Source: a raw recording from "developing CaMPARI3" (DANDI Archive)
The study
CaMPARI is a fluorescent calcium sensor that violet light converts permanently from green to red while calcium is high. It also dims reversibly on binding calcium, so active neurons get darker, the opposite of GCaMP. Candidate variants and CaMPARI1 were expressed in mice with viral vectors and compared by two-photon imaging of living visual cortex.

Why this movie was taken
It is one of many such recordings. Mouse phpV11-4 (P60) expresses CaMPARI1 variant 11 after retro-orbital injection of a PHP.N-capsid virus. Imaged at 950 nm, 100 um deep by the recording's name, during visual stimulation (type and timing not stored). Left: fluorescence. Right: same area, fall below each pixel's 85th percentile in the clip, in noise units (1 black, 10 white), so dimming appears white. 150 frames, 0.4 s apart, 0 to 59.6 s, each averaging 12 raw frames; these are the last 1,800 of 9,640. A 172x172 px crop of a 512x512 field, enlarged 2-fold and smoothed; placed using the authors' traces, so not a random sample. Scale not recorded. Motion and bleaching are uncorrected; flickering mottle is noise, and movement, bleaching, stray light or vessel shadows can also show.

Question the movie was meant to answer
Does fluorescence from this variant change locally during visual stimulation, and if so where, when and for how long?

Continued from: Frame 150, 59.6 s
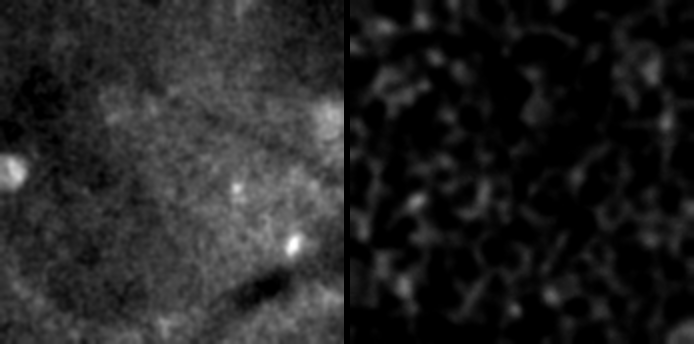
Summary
In this visual cortex, CaMPARI1 variant 11 fills scattered somata and dense neuropil. When a neuron fires, calcium enters through voltage-gated channels and binds the sensor, dimming it until pumps clear the calcium and the sensor releases what it held. Until about 24 s, only the second soma, at the edge opposite the first, shows weak candidate signals: it is 4 to 6% down from about 8.8 to 12.0 s, longer than the surrounding neuropil.

The second soma then dims strongly from 24.4 s, reaches about 11% at 26.4 s and recovers gradually by 30.8 s. The faint soma follows: its dimming appears by 31.6 s, holds at about 11% from 34.0 to 34.8 s and is essentially gone by 37.2 s. The second soma responds strongly again from 44.8 s, is about 10% down at 45.6 s, holds near 9% until 47.6 s and recovers in steps, fully only by 54.8 s. It also dips 6 to 8% around 33.6, 40.4, 52 and 56.4 s. The first soma never clearly responds.

The neuropil repeatedly dims by 2 to 4% and recovers across the whole field, as at 8.4, 24.8, 33.6, 40.4, 45.6 and 56.4 s. Shared synaptic input could contribute, but movement or changing light remains likely. At 59.6 s only small, unresolved spots remain.

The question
The movie answers partly. Fluorescence does change locally, most convincingly at the faint soma, for about 5 s (33.2 s shows it well). The second soma also changes, for about 6 s from 24.4 s and again for at least 4 s from 44.8 s (45.2 s shows the start). These signals grow in place, exceed or outlast the neuropil's swings, and recover, as calcium responses should. Their size, about a tenth of the fluorescence (any detector offset not removed), matches the typical peak response of CaMPARI1 in mouse V1 neurons, about 10% (PMC9871923).

Confidence is lower for the second soma: it is cut off by the crop edge and dims with nearly every field-wide dip, about twice as deeply as ordinary neuropil. Sideways movement is very small, but focus shifts are not excluded. Two small unresolved sites, one in the dim corner tissue (42.4 to 44.4 s) and one beyond the vessel (around 24.8 s), exceed chance; the other neuropil patches do not clearly do so. Without stimulus timing, no response can be called visually driven.

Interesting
1. The second soma's dips coincide with those of the whole field, yet are over twice as deep and outlast them in the two strongest episodes. The neuron could be strongly coupled to activity shared across the neuropil, or simply sit where focus shifts cost it most light. That the dips coincide is fairly sure; the cause is unknown. A sensor without calcium sensitivity, or a second structural colour, imaged in the same way would separate the two.

2. The faint soma loses half of its signal within about 1.5 s after its plateau, while the second soma needs nearly 3 s from its first peak. CaMPARI1 unbinds calcium slowly (PMC6202339), which may stretch both, but one sensor should not give the slower decay by itself if the faster cell shows its limit. Continued firing in the second soma is therefore plausible. Confidence is low, with few events and overlapping field changes. Recording spikes from the same cell while imaging would separate firing from sensor kinetics.

3. The first soma, one of the brightest, stays quiet. It might be untuned to the stimulus, naturally silent, or overloaded with sensor that buffers calcium. That it lacks a clear response is fairly sure; the cause is unknown. Broader stimuli, direct stimulation of the cell, and comparing response size with expression across many neurons would distinguish these.

